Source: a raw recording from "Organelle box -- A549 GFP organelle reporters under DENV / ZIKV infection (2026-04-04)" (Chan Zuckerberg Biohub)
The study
Live A549 human lung adenocarcinoma cells, each well carrying one GFP-tagged organelle marker, were imaged in 3D every 6 hours on a spinning-disk confocal in three conditions: uninfected, Dengue-virus-infected and Zika-virus-infected. For this marker there is one well per condition, with nine fields each.

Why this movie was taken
It is one field of the uninfected control well (D1), for comparison with the infected wells; it was not chosen for what it shows and may be uneventful. Left panel: GFP-tagged EDC4, a marker for P-bodies, as a maximum projection that may not span the cells' whole depth. Right panel: label-free phase of the same field, one plane, reconstructed from brightfield. Both are grey. 0.352 µm per pixel. Five frames, at 0, 6, 12, 18 and 24 h after the first; filming began a few hours after virus was added to the infected wells, and no virus was added here. Fluorescence is reduced in size and shown with gamma 0.7 and fixed contrast; the brightest parts can saturate. Bleaching, drift and focus are uncorrected. Cells can move, divide or detach unseen between frames. Fields of one well may overlap and are not independent replicates.

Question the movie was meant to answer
Without virus, how do the EDC4 signal, its distribution in the cells, and the cells' number and shape compare across 24 h?

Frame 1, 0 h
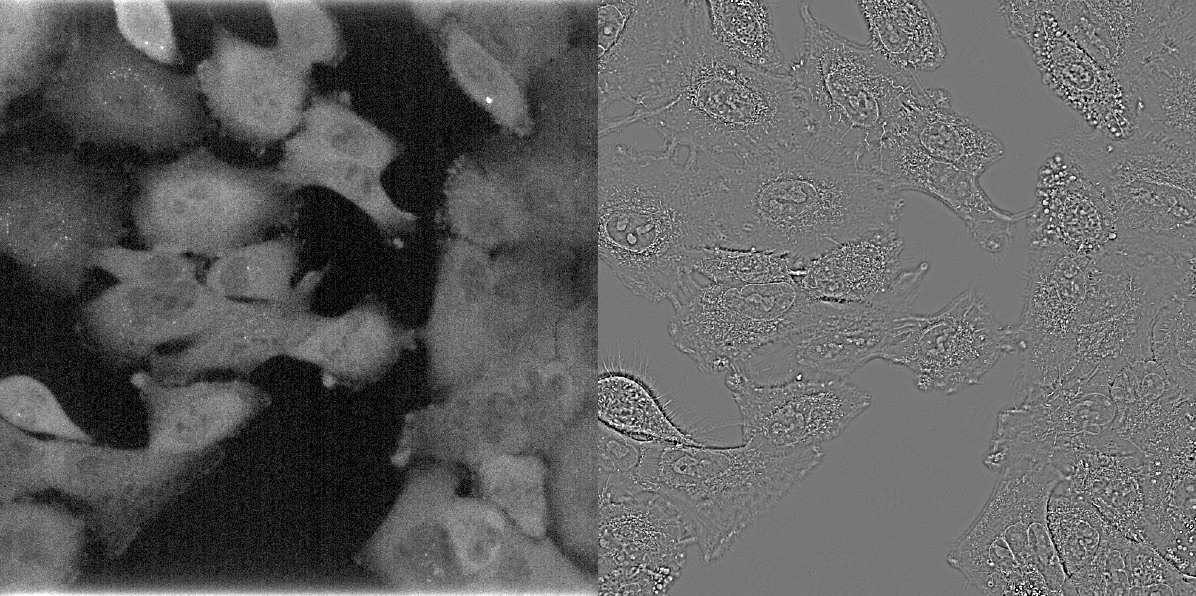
These are A549 cells, an epithelial line from a human lung tumour, growing as a broken sheet and carrying GFP-tagged EDC4. EDC4 is known to scaffold mRNA decapping, bringing DCP2 together with its activator DCP1. It concentrates with untranslated mRNAs in P-bodies, membraneless condensates that exchange material with a dispersed cytoplasmic pool. Flaviviruses have been reported elsewhere to disturb P-bodies, so this virus-free well shows how much EDC4, cell number and cell shape drift on their own over 24 h.

At the start, most EDC4 signal is dispersed through the cytoplasm, with small puncta, probably P-bodies, in some cells. Many nuclei are dimmer but not empty, with darker spots matching nucleoli; cytoplasm above and below could contribute to that nuclear signal in the projection. Brightness and puncta vary between neighbours: two dim, well-spread cells on the left each hold a scatter of puncta around the nucleus, while several brighter cells show almost none. Expression, cell thickness and focal depth could all contribute. One spot about 2 µm wide, in a granule-filled cell at upper right, looks too large for a typical P-body and may be an aggregate.

Most cells are flat and attached, with open substrate left to occupy. One compact, tapered cell bristles with fine fibres, probably retraction fibres left as its edge withdrew. Dense granules around many nuclei are probably vesicles or lipid droplets.

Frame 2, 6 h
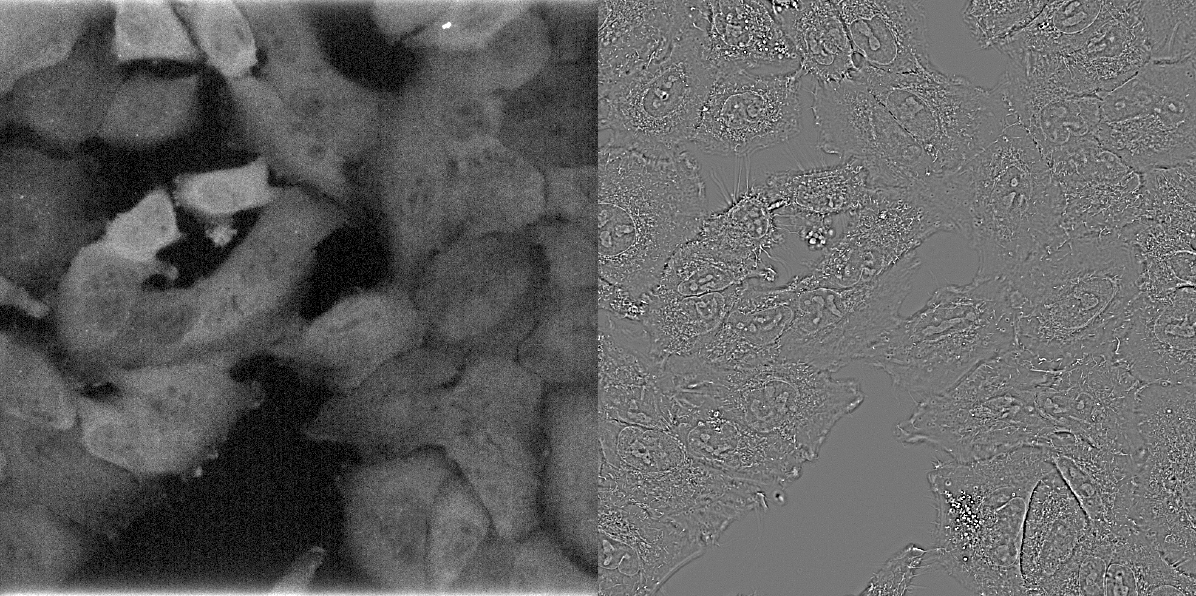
The cells have spread and migrated into the open substrate, raising coverage of the field from about 63% to 75%. The channel between the two islands is now bridged across its middle, leaving smaller gaps, and flat, thin margins face the remaining space. Typical EDC4 brightness within cells is about a tenth lower, while two compact neighbours are the brightest in the area. Spreading could lower the signal where cells become thinner than the optical section, but a maximum projection does not add up thickness, so expression differences or bleaching could contribute as much.

Those two compact cells lie side by side, nearly equal in size and brightness, with fine fibres reaching out from their edges and a short refractile bar between them, possibly a leftover intercellular bridge. A single broad, EDC4-bright cell occupied almost this place before and is gone; each of the two has about a third of its area and half its summed EDC4 signal. They are probably its daughters, not yet fully respread, though no mitosis was caught and two cells that moved in and retracted are not excluded. A blebbed, GFP-containing body beside them is probably a fragment of a dying or shedding cell.

EDC4 remains mostly dispersed, with fewer puncta visible, including in the dim cell at the left edge. P-bodies may have dissolved, or simply left focus. A bright elongated spot about 3 µm long in a cell at the top looks too large for a typical P-body and may be an aggregate.

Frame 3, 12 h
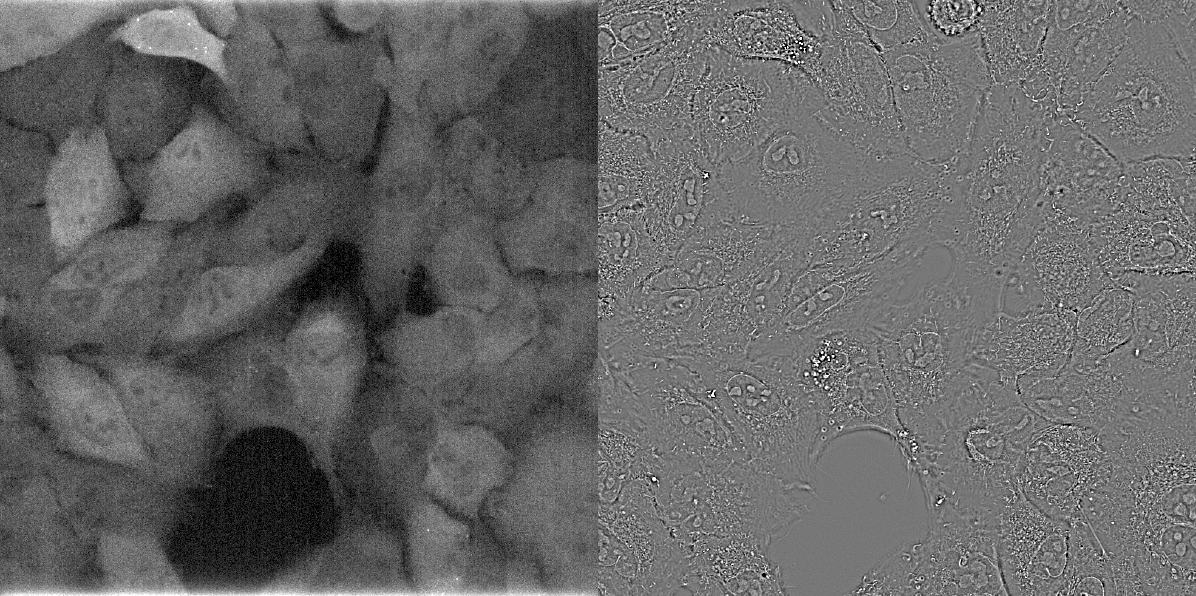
The sheet is nearing confluence as cells spread and migrate into the remaining substrate, now covering almost 90% of the field. The upper gap has almost disappeared, and the lower one has shrunk to a rounded opening that still runs out of the field below. Its smooth, inward-curving upper margin suggests tension along the edge. In other epithelia an actomyosin cable can produce this shape, but actin is not labelled here, and spreading lamellae could also be closing the gap.

The compact pair has probably flattened: two broader, somewhat dimmer cells now lie nearby, with nucleoli showing as dark spots. If they are the same cells, this favours respreading, perhaps after division, over progressive retraction. Each covers about twice its earlier area, yet brightness fell by only about 10% in one and 25% in the other, and both still outshine their neighbours. Thinning alone therefore explains little of their EDC4 signal; a high expression level shared by the pair fits better. The blebbed fragment is gone from its former place.

Most EDC4 remains dispersed. Small puncta, probably P-bodies, stand out in the compact, bright cell at the top, which holds about eight, and more faintly in a dim, vesicle-rich cell above the gap, so they still vary between uninfected cells. A rounded cell at the top edge could be entering mitosis or detaching; no chromosomes are resolved to decide.

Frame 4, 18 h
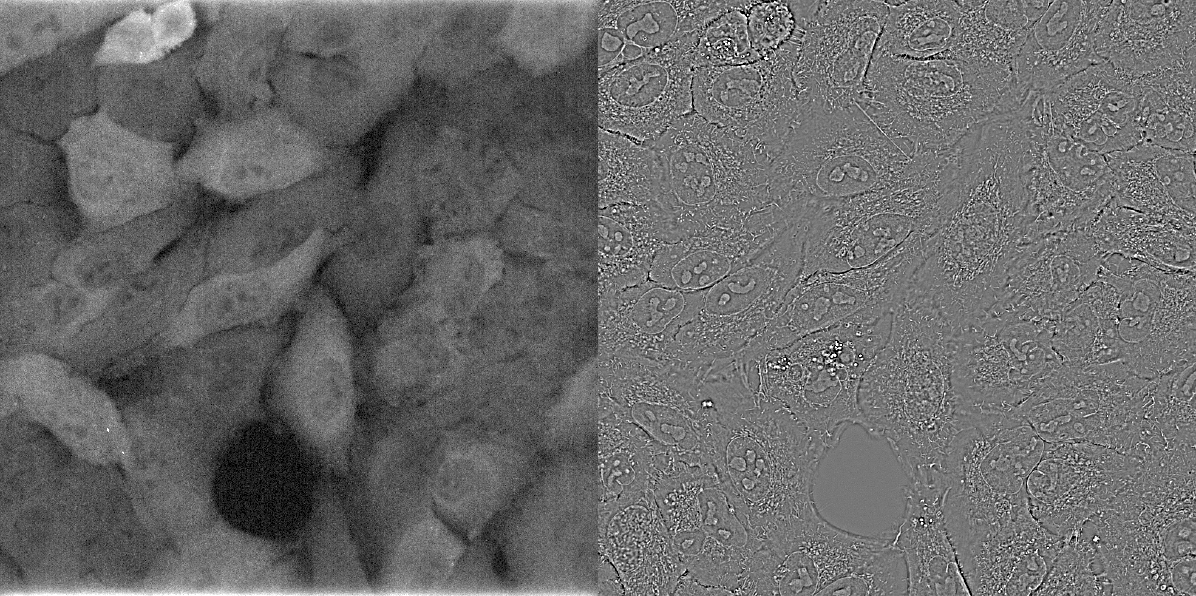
The sheet is now almost closed: cells have covered the upper gap and shrunk the lower one to an enclosed, rounded hole about 35 to 40 µm across. That opening closed mainly from its lower-left side while its upper margin barely advanced. This uneven progress points to spreading or crawling by particular cells, and a uniformly tightening cable alone would not explain it, although edge tension may still contribute.

Where one compact, EDC4-bright cell lay at the top, two smaller, equally bright cells now touch along a sharp boundary, one of them rounded. Each has a little under half the earlier cell's area and about half its summed EDC4 signal, so they are probably daughters of a division between frames; a bright neighbour was already partly in view, so two cells rounding together is less likely but not excluded. About eight puncta have fallen to two small ones in the less rounded cell. In human cells P-bodies disassemble around mitosis, reassemble late in cytokinesis, and are fewer in daughters than in the mother (PMC3534667), which would fit, though focus or saturation could hide some.

Elsewhere EDC4 stays mostly dispersed, with two bright puncta at the edge of one lower-left cell. The earlier compact pair can still be recognised as two EDC4-bright cells at upper left; one has broadened further and dimmed slightly, so spreading may contribute, but both stay bright, as a lasting expression difference would predict. The rounded cell's fate at the top edge is unclear.

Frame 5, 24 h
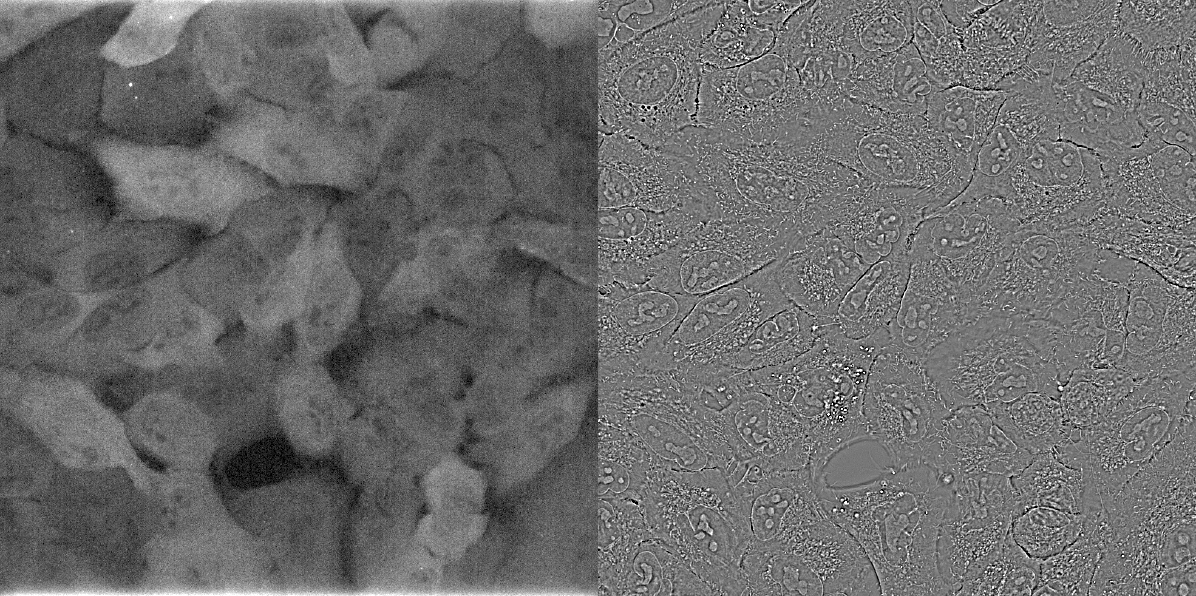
The sheet is close to confluence, and cells are now rearranging within it as well as covering substrate. The last gap has flattened into a small oval of roughly 350 µm², about a third of its previous area, closing mostly from below, where a broad, thin cell borders it. Its upper margin moved little, so this again favours crawling or spreading by particular cells over uniform edge tension.

In the centre, the long EDC4-bright cell is no longer recognisable and several shorter cells occupy the area; division or migration could explain this. At lower right, a compact, bright pair has replaced a single bright cell. Each has about half that cell's area and a little over half its summed EDC4 signal, so they are probably its daughters, although no mitosis was caught. At the top, one tapered bright cell remains clear; its partner may have flattened or left the field.

EDC4 is still mainly dispersed. A dim cell near the top shows two distinct puncta, probably P-bodies. Across 24 h without virus, cell shape and coverage changed far more than EDC4's overall distribution, and puncta varied between cells and over time, a background for judging infected wells.

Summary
EDC4 is known to scaffold mRNA decapping and to exchange between cytoplasm and P-bodies. In this uninfected field it stayed mostly dispersed throughout, while the A549 cells divided and closed their sheet around it.

At 0 h the cells formed broken islands covering about 63% of the field, and several carried small puncta, probably P-bodies. By 6 h cells bridged the channel between the islands; the whole-field shift was about 10 µm at most, too little to explain this. At 12 h only small openings and one larger one remained, and a compact, bright pair had probably flattened, each cell doubling its area while dimming only 10 to 25%, so thinning explains little of its brightness. By 18 h one main opening was left. It narrowed to about 350 µm² by 24 h, mostly from its lower side, which favours spreading or crawling by particular cells over uniform tension, and coverage reached about 98%.

Compact pairs at 6, 18 and 24 h are probably daughter cells: each replaced one bright cell, and its two near-equal halves together held roughly that cell's EDC4 signal. No mitosis was resolved. A blebbed body at 6 h was probably debris from a dying or shedding cell.

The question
The movie answers much of this for one field. Distribution is clearest: EDC4 is mainly cytoplasmic and dispersed in all five frames. Typical brightness within cells dipped by about 12% at 6 to 12 h and was within about 5% of its start at 24 h, so there is no steady loss; the field total rose mainly because cells covered more of it. Brightness varies strongly between neighbours, and one bright pair stayed bright from 6 to 24 h as it spread, which points to expression more than thickness.

Puncta are most widespread at 0 h, then sparse and variable, but focus and resolution prevent a firm claim that P-bodies declined. Two other uninfected fields of this well do not share the trend: one gained many puncta by 24 h, mostly in a few very dim cells, and the other showed almost none throughout.

Cell shape clearly shifts from spread cells with free edges (0 to 6 h) to closely packed neighbours (18 to 24 h). Rough counts by eye give about 30 nuclei at 0 h, mid-40s at 12 h and about 55 at 24 h; division probably contributes, but migration into the field cannot be separated. Comparison with infection needs the other wells.

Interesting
1. A vesicle-rich cell persists above the closing gap at 12, 18 and 24 h, and a few faint puncta lie in its area at 12 h. It may be storing lipid or be stressed, with altered mRNA turnover. Confidence is moderate for persistence and low for a link to P-bodies. Lipid and lysosome dyes with DCP1A staining would test it.

2. A large EDC4 spot, about 2 µm, in an upper-right cell at 0 h resembles the one of about 3 µm at the top at 6 h, if that cell moved some 30 µm. It may be a long-lived aggregate rather than an ordinary P-body. Confidence is low. Photobleaching recovery, DCP1A co-staining and cycloheximide, which is known to dissolve P-bodies, would help separate them.

3. The last gap closes unevenly from 12 to 24 h, its upper margin almost stationary. Cells on that side may be less motile or more strongly anchored. Confidence is moderate for the asymmetry and low for its cause. Imaging actin and adhesions every few minutes, with Rac or myosin inhibition, would test this.

